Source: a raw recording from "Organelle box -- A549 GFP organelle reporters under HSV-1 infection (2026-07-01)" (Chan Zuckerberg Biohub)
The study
Live A549 human lung adenocarcinoma cells, each well carrying one GFP-tagged organelle marker, are left uninfected or infected with mCherry-tagged herpes simplex virus 1 (HSV-1) at MOI 3 and imaged on a spinning-disk confocal every 3 h.

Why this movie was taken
It is one of 9 uninfected control fields (well A3) for this marker, to set beside 16 infected fields (well B3). Nobody chose it for what it shows. Four panels of one field: top left, GFP-tagged SLC3A2 (plasma membrane marker), a maximum projection that may not span the cells' whole depth; top right, label-free phase, one plane; bottom left, the virus's mCherry channel, one plane; bottom right, Hoechst (DNA), one plane. 0.351 µm per pixel. Only 7 frames, at 0, 3, 6, 9, 12, 15 and 18 h after virus was added to the infected wells; cells can move, divide or detach unseen between frames. Fluorescence is shown with gamma 0.7 and fixed contrast; the brightest parts can saturate. No correction for bleaching, drift or focus. Fields of one well may overlap and are not independent replicates.

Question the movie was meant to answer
Without virus, what do the cells, their SLC3A2 signal and their nuclei do over 18 h, as a baseline for the infected well?

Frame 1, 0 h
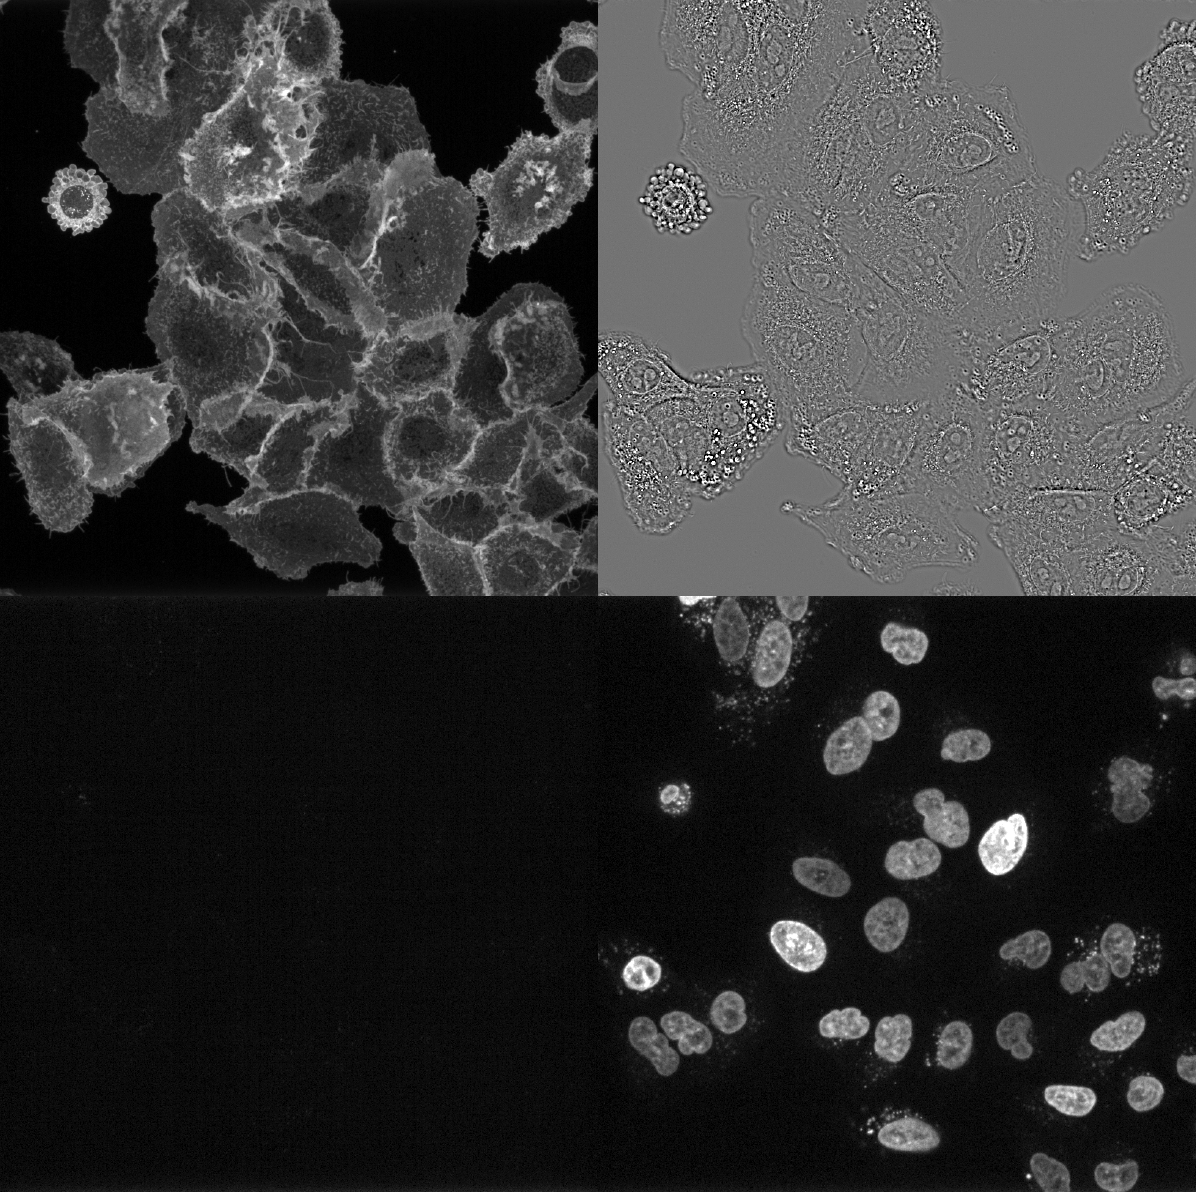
These A549 cells are lung carcinoma epithelial cells growing as a loose, sub-confluent island, and the tagged protein, SLC3A2 (CD98 heavy chain), outlines their surfaces. From other work, SLC3A2 carries amino-acid transporter light chains such as LAT1 and xCT to the plasma membrane (PMC10562705) and associates with β1 integrins (PMC3125211), linking nutrient uptake to adhesion. HSV-1 can remodel host membranes and nuclei, so this uninfected well shows what culture and imaging alone do over 18 h.

At 0 h most cells are spread and attached, and cover a little over 70% of the field. SLC3A2 marks the cell faces, fine protrusions at free edges and, most strongly, cell borders, where overlapping or folded membranes add up in the projection. A few cells are much brighter, which could reflect expression level or thickness.

The nuclei, roughly 37 counting those cut by the field edge, are in interphase, with nucleoli excluding Hoechst; none shows condensed mitotic chromosomes. Many are lobed or notched, as is common in aneuploid carcinoma lines, so irregular nuclei here are not a viral effect. Two large nuclei hold by far the most Hoechst, at least twice that of typical neighbours, perhaps from replicated DNA or dye retention; a compact one at the left is as bright per area as the dimmer of these two but small. Cytoplasmic Hoechst puncta are probably dye in acidic vesicles. One isolated cell is rounded and blebbed, with a small nucleus in this plane; it may be dying or only poorly attached.

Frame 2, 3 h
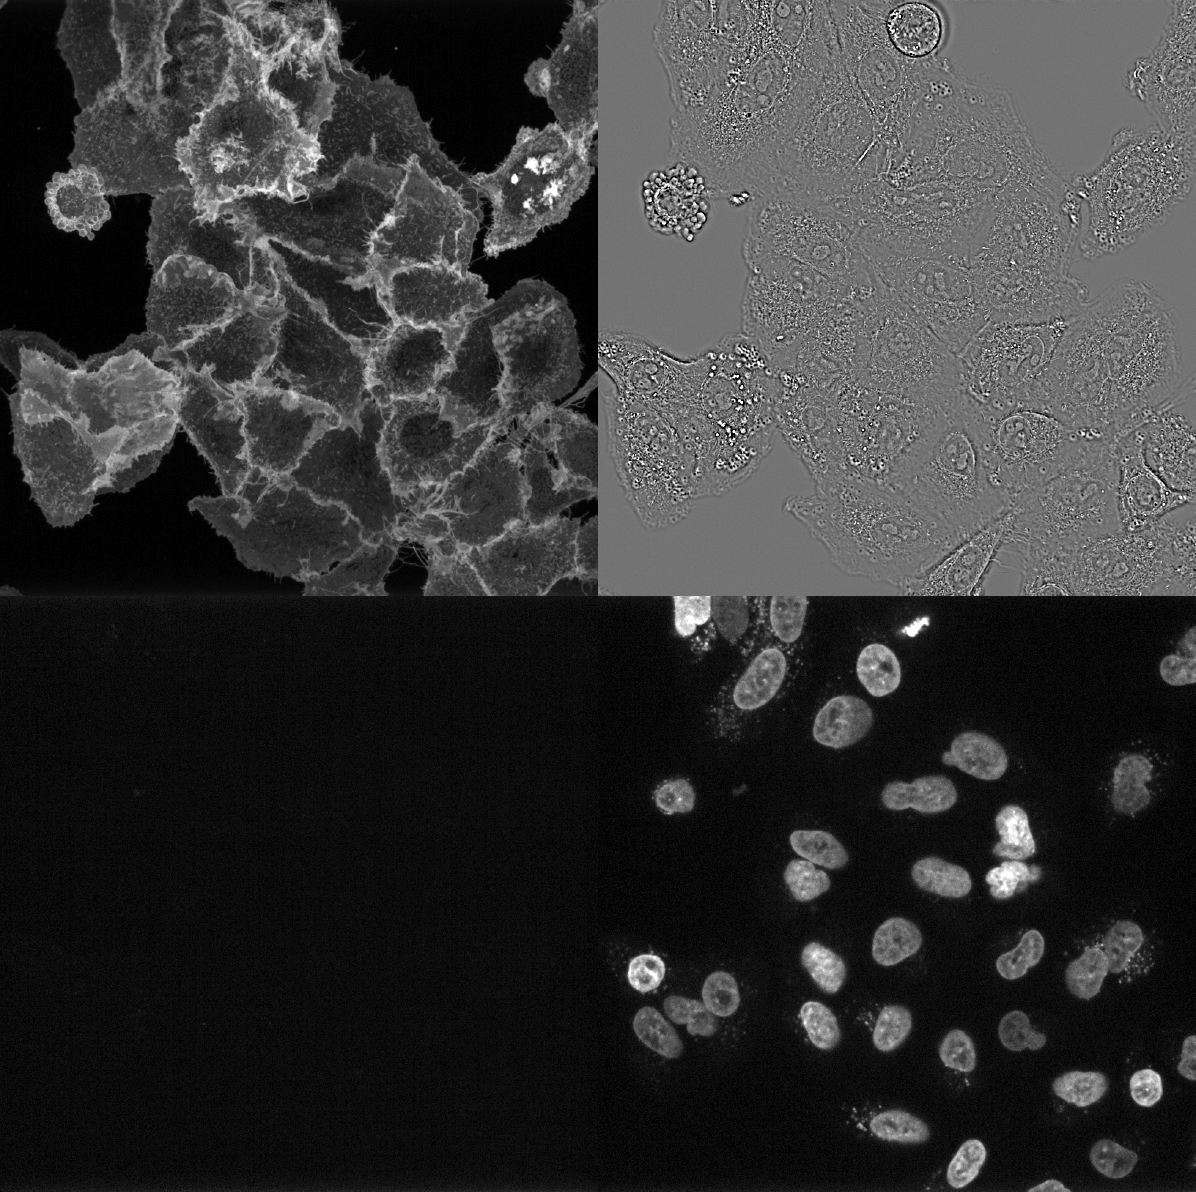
The culture is proliferating. At the upper edge of the island one cell is in mitosis: it has rounded up, and its Hoechst signal is condensed into a compact bar, probably a metaphase plate seen edge-on. Both Hoechst-rich nuclei from 0 h have probably divided unseen. Where one lay in a single broad cell, two bright, irregular nuclei now sit close together, and SLC3A2 outlines two smaller cells with a border between them. One of these daughters already has small, dimmer DNA bodies at its edge, perhaps micronuclei from missegregated chromosomes. The other nucleus is replaced by two moderately bright ones with a new SLC3A2 border between them, and in both cases the pair together holds about as much Hoechst as the single nucleus did. Their earlier brightness therefore probably included replicated DNA, although the brighter pair still outshine most neighbours, so ploidy or dye retention may add to it.

Neighbouring cells shift and reshape, but the island stays cohesive. In the spread cell at its upper right, SLC3A2 patches have brightened; a projection cannot tell surface folds from internalised protein. The rounded, blebbed cell persists and now shows a larger, intact nucleus, which argues against apoptosis so far. mCherry remains dark, so rounding and chromatin condensation here belong to the uninfected baseline.

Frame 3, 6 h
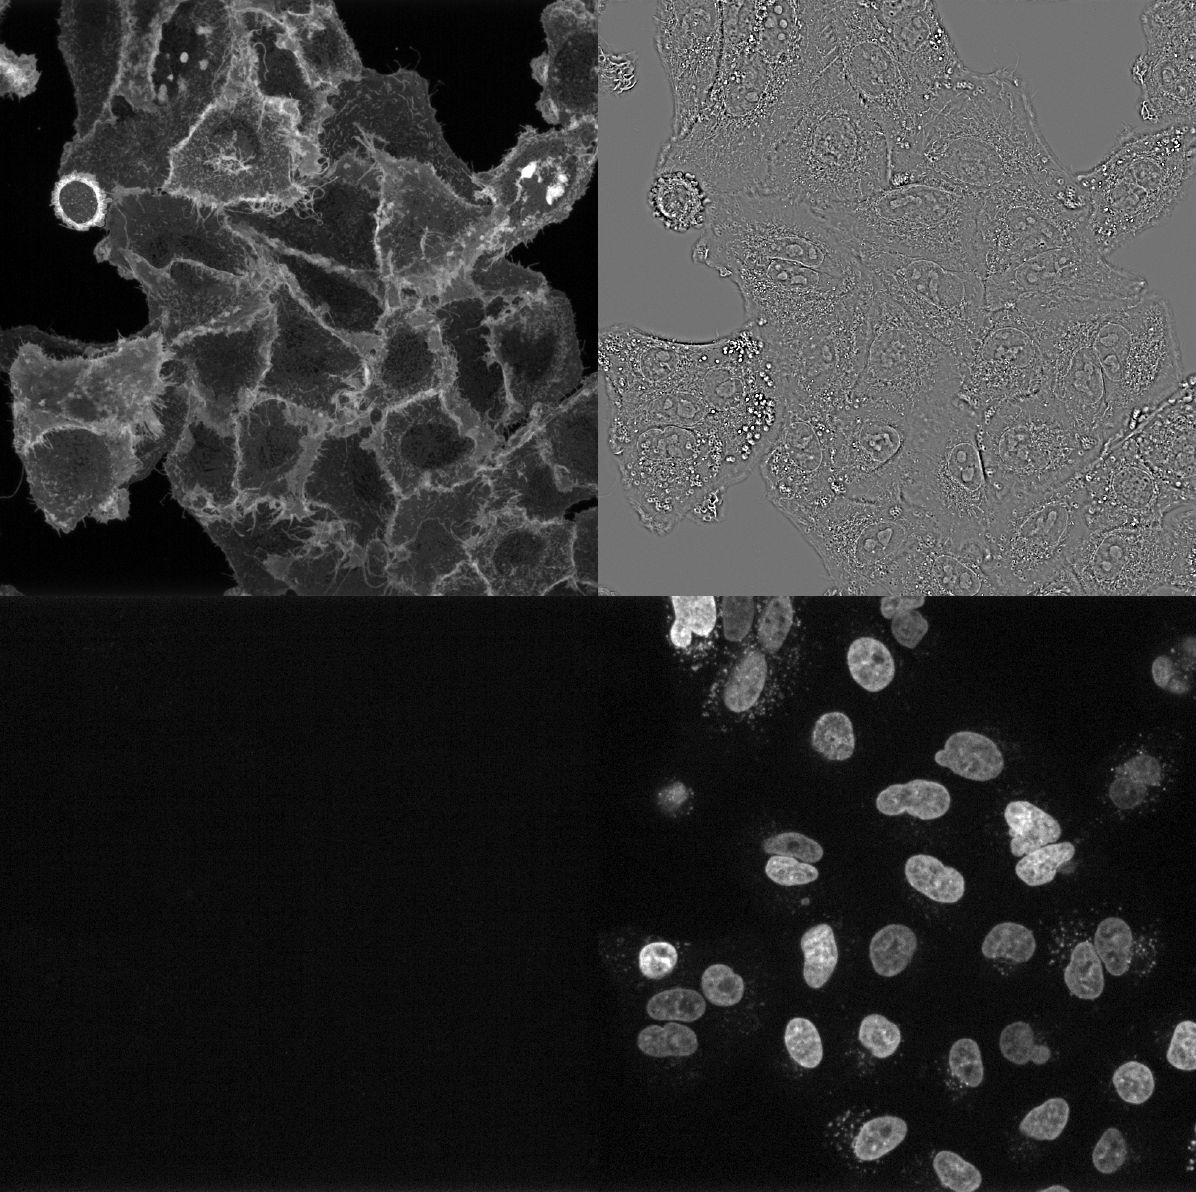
The cell in mitosis at 3 h has probably finished dividing. The round cell and its compact Hoechst bar are gone, and two small, dim, touching interphase nuclei now lie at that edge among flattened cells, which supports the metaphase reading. The probable daughter pair from the earlier division is further along: its crumpled, bright nuclei have enlarged and smoothed into finer chromatin texture, consistent with decondensation and nuclear growth in early G1, while the surrounding SLC3A2-marked membrane has spread. A small, dim DNA body still sits against one of them. No mitotic figures remain visible.

Nuclear shape also changes without division: one dumbbell-shaped nucleus has become kidney-shaped, probably as cytoskeletal forces shift while cells reshape.

The rounded cell now touches the island edge. SLC3A2 forms a bright, tighter ring around it, but phase still shows small blebs at its rim, so blebbing has lessened rather than stopped. Its nucleus is dim and blurred, probably because it has left the Hoechst plane as the cell rounds. Rounded SLC3A2 patches have appeared in another upper cell, perhaps internalised membrane. mCherry stays dark.

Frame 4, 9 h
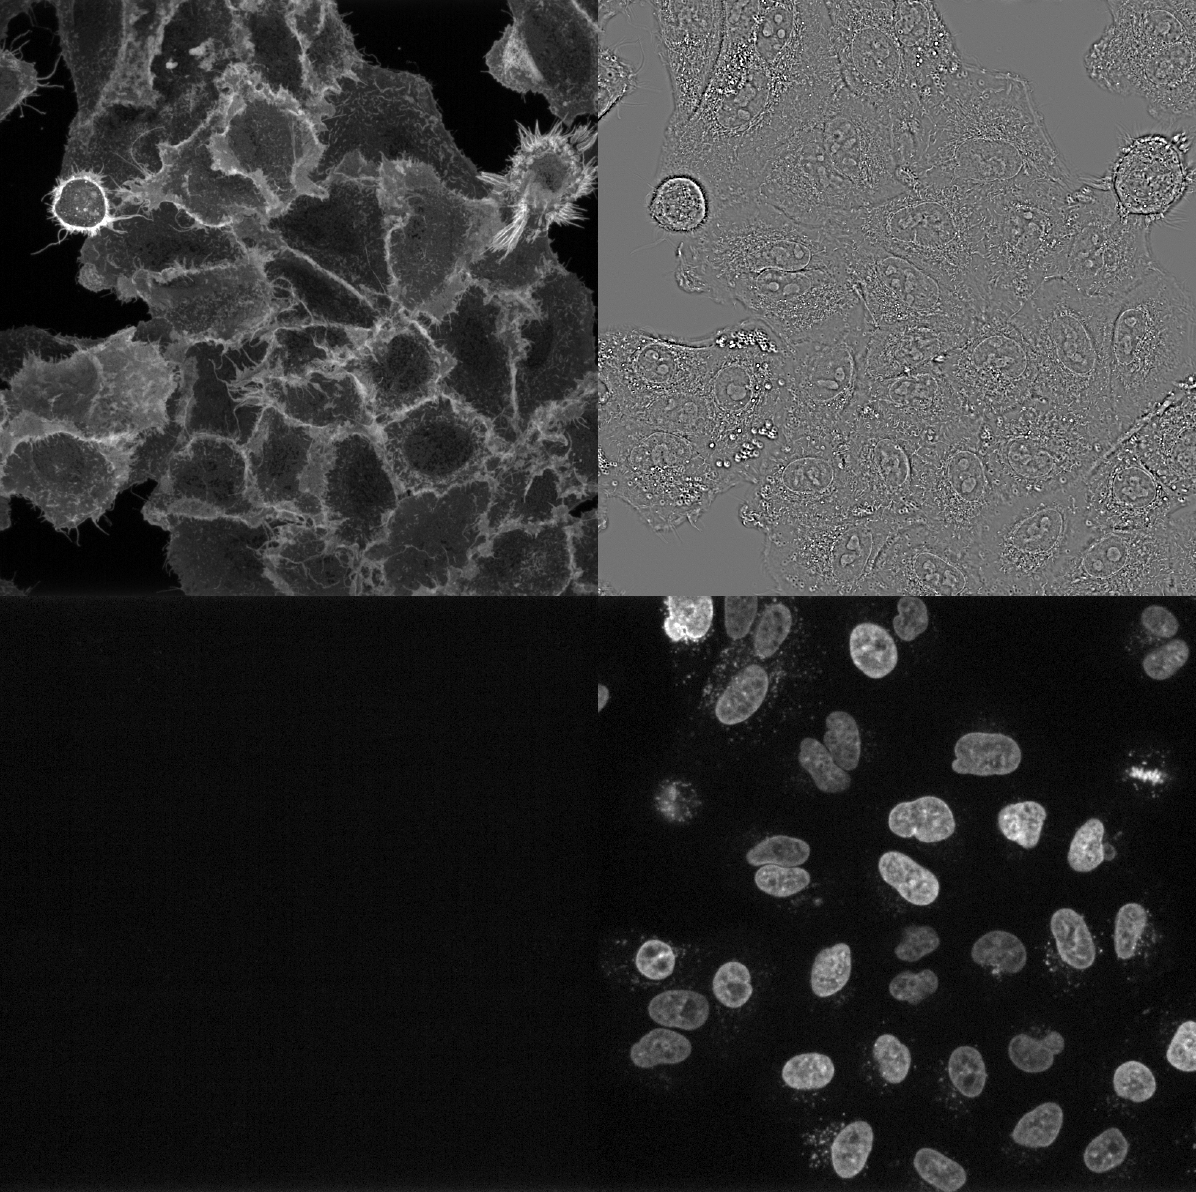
Division continues without virus, and a new cell has entered mitosis. The upper-right cell that carried bright SLC3A2 patches has rounded up, with its chromosomes aligned in a bar-shaped metaphase plate. Its membrane bristles with SLC3A2-marked spikes, probably retraction fibres that keep it anchored. At 6 h it seemed to hold two overlapping nuclei; if it was binucleate, both sets have joined one plate. The patches have dispersed, so they did not mark a dying cell.

Two other cells have probably divided unseen: a single nucleus in each has been replaced by two smaller, dimmer ones, and SLC3A2 borders now separate smaller cells there. The earlier bright daughters have moved apart. The small DNA body seen beside one of them since 3 h is now a distinct round body against the nucleus, a micronucleus or nuclear bleb left over from that division.

The rounded cell beside the island has lost its blebs; it is smooth in phase and extends fine SLC3A2-marked protrusions, so its blebbing is reversible. Its Hoechst is faint and punctate in this plane. mCherry remains dark.

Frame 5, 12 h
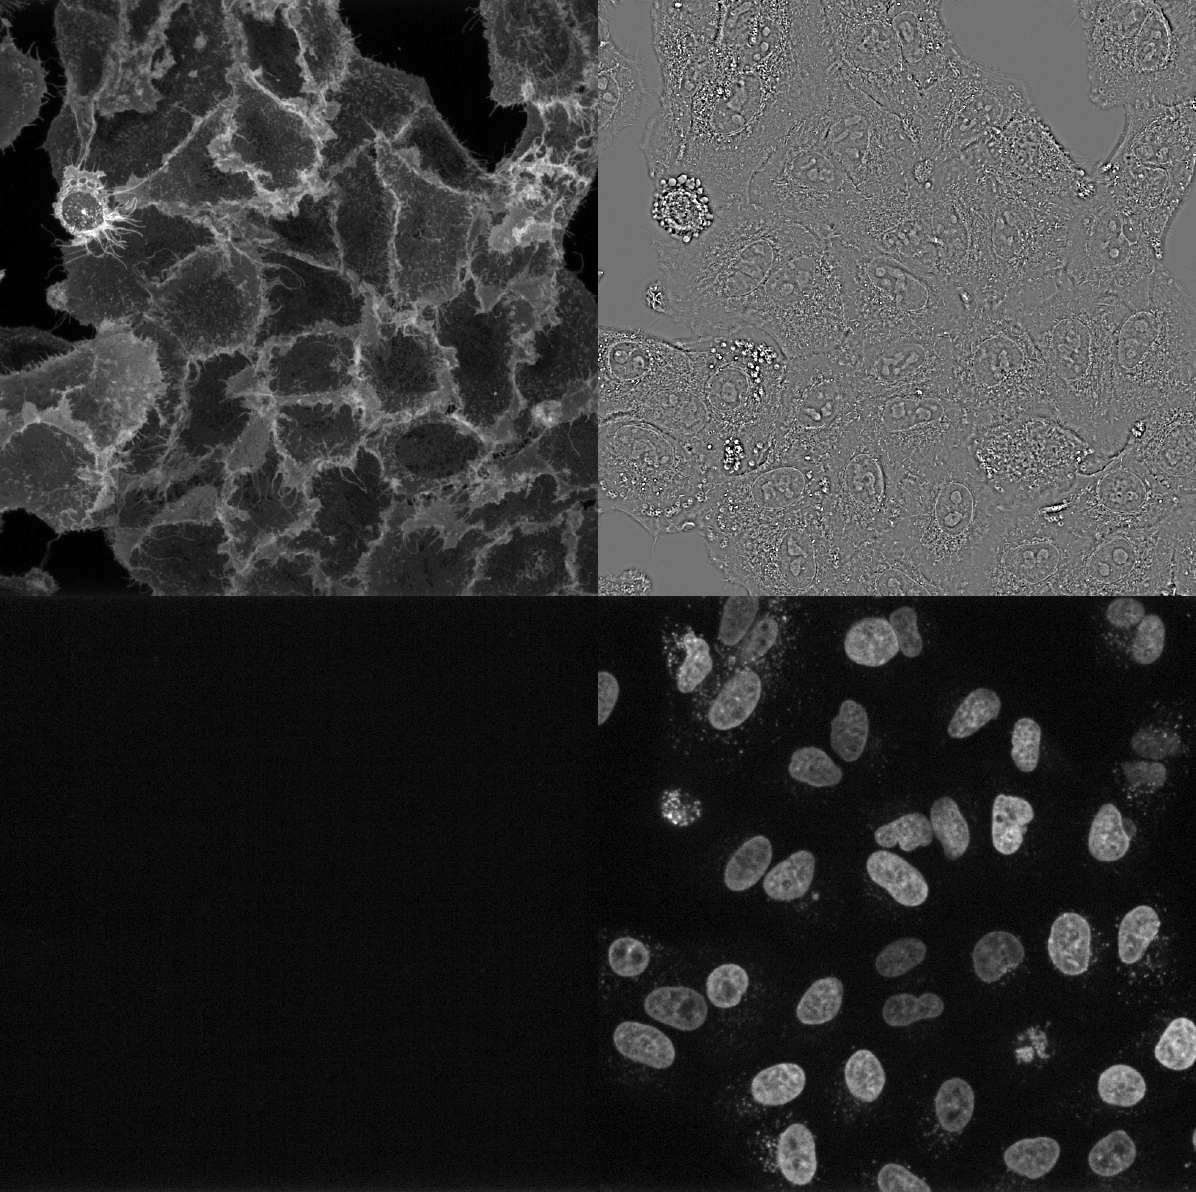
The island keeps growing without virus. The metaphase cell at its upper-right edge has divided: two small, dim interphase nuclei replace the plate, and the spiky rounded cell has flattened into ruffled, SLC3A2-rich membrane reaching toward its neighbours. Probably, renewed adhesion lets the daughters respread. Two other cells have probably divided unseen: a broad nucleus near the upper edge and a notched one in the interior have each given way to a smaller pair, with new SLC3A2 borders nearby. At the upper left, a very bright notched nucleus has given way to one with about half the Hoechst, and a new SLC3A2 border crosses that cell, so it may have divided with its sister out of view.

In the lower right, a bilobed nucleus has become clumps of condensed chromatin, and phase shows no nuclear outline. This is probably prometaphase, with chromosomes not yet aligned; the cell is oval and unblebbed, making apoptosis less likely. Hemmed in by neighbours, it has swollen without the retraction fibres seen at 9 h. The small DNA body persists beside its daughter nucleus, so it is stable.

The rounded cell is blebbing again. Its Hoechst puncta resemble those it carried at 0 h, and a nucleus may lie outside this plane, so blebbing alone does not show that it is dying. mCherry stays dark.

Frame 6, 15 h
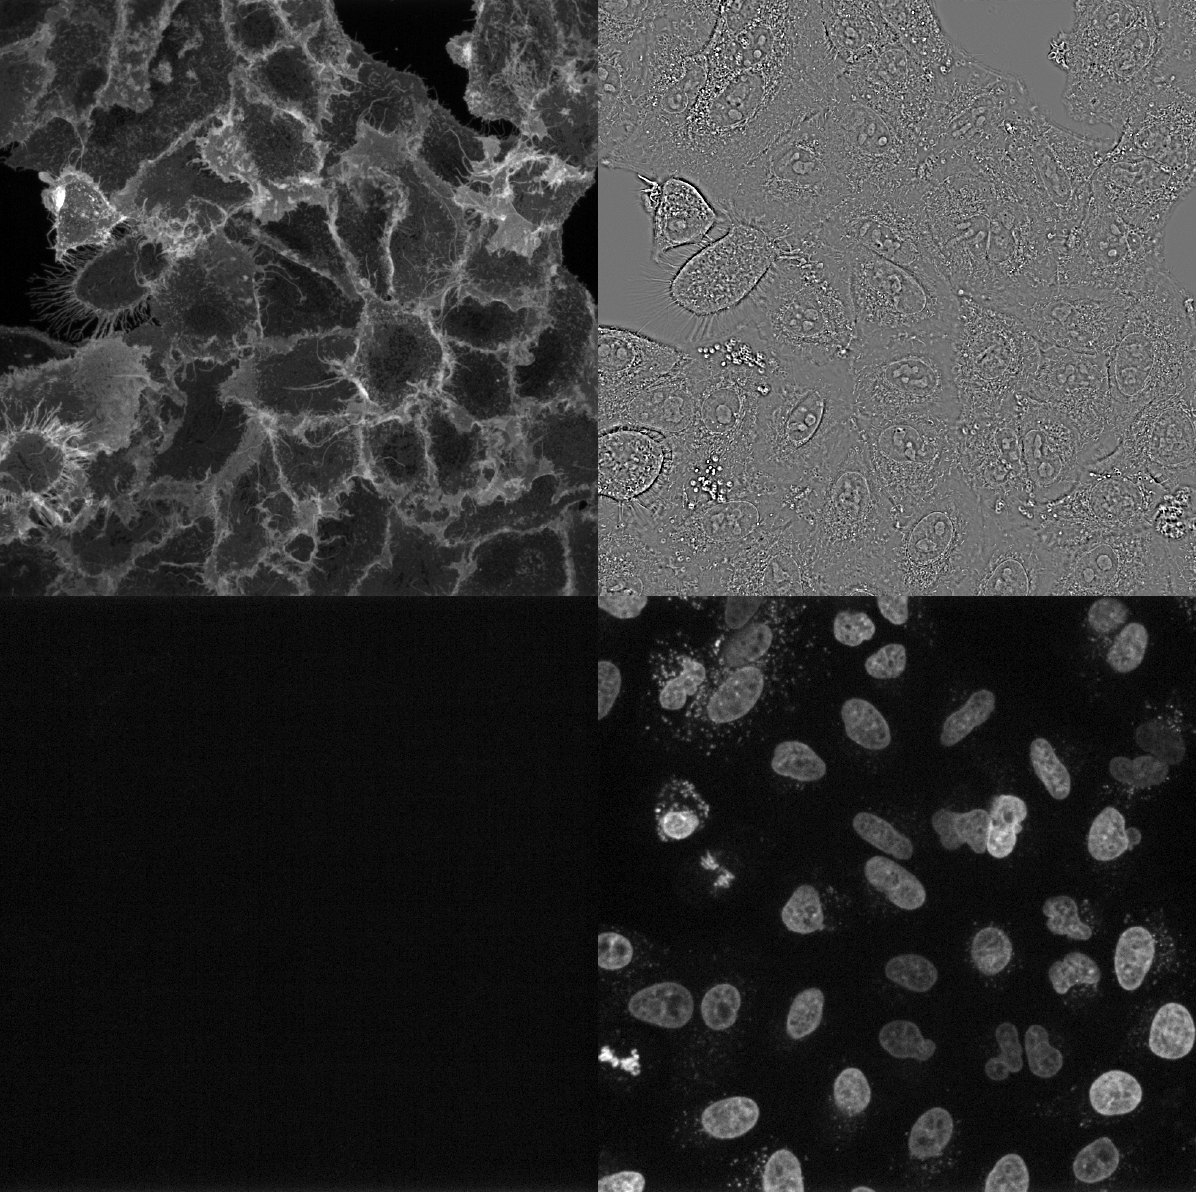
The island is still dividing without virus. The prometaphase cell in the lower right has completed mitosis: two small, dim, lobed nuclei replace its chromosome clumps, with an SLC3A2-marked border between them. One has a small rounded DNA lobe or micronucleus at its end, perhaps from chromosomes that lagged at division.

Two more cells, at the left free edge and lower left, have entered mitosis. Their chromatin is condensed into irregular clumps, probably prometaphase, and both have retracted, leaving radiating SLC3A2-marked retraction fibres. In other cultured cells such fibres guide daughters back into the mother's footprint (PMC7614879). The left-edge cell is probably one of the two neighbours seen there at 12 h. Near the upper edge and at right, single nuclei have given way to smaller pairs, suggesting two unseen divisions.

The rounded cell has become angular and smoother, with an intact, rimmed nucleus in which phase shows a nucleolus, beside cytoplasmic Hoechst puncta. It is therefore probably alive: its earlier nuclear loss was an effect of the imaging plane, and its blebbing is reversible. mCherry stays dark.

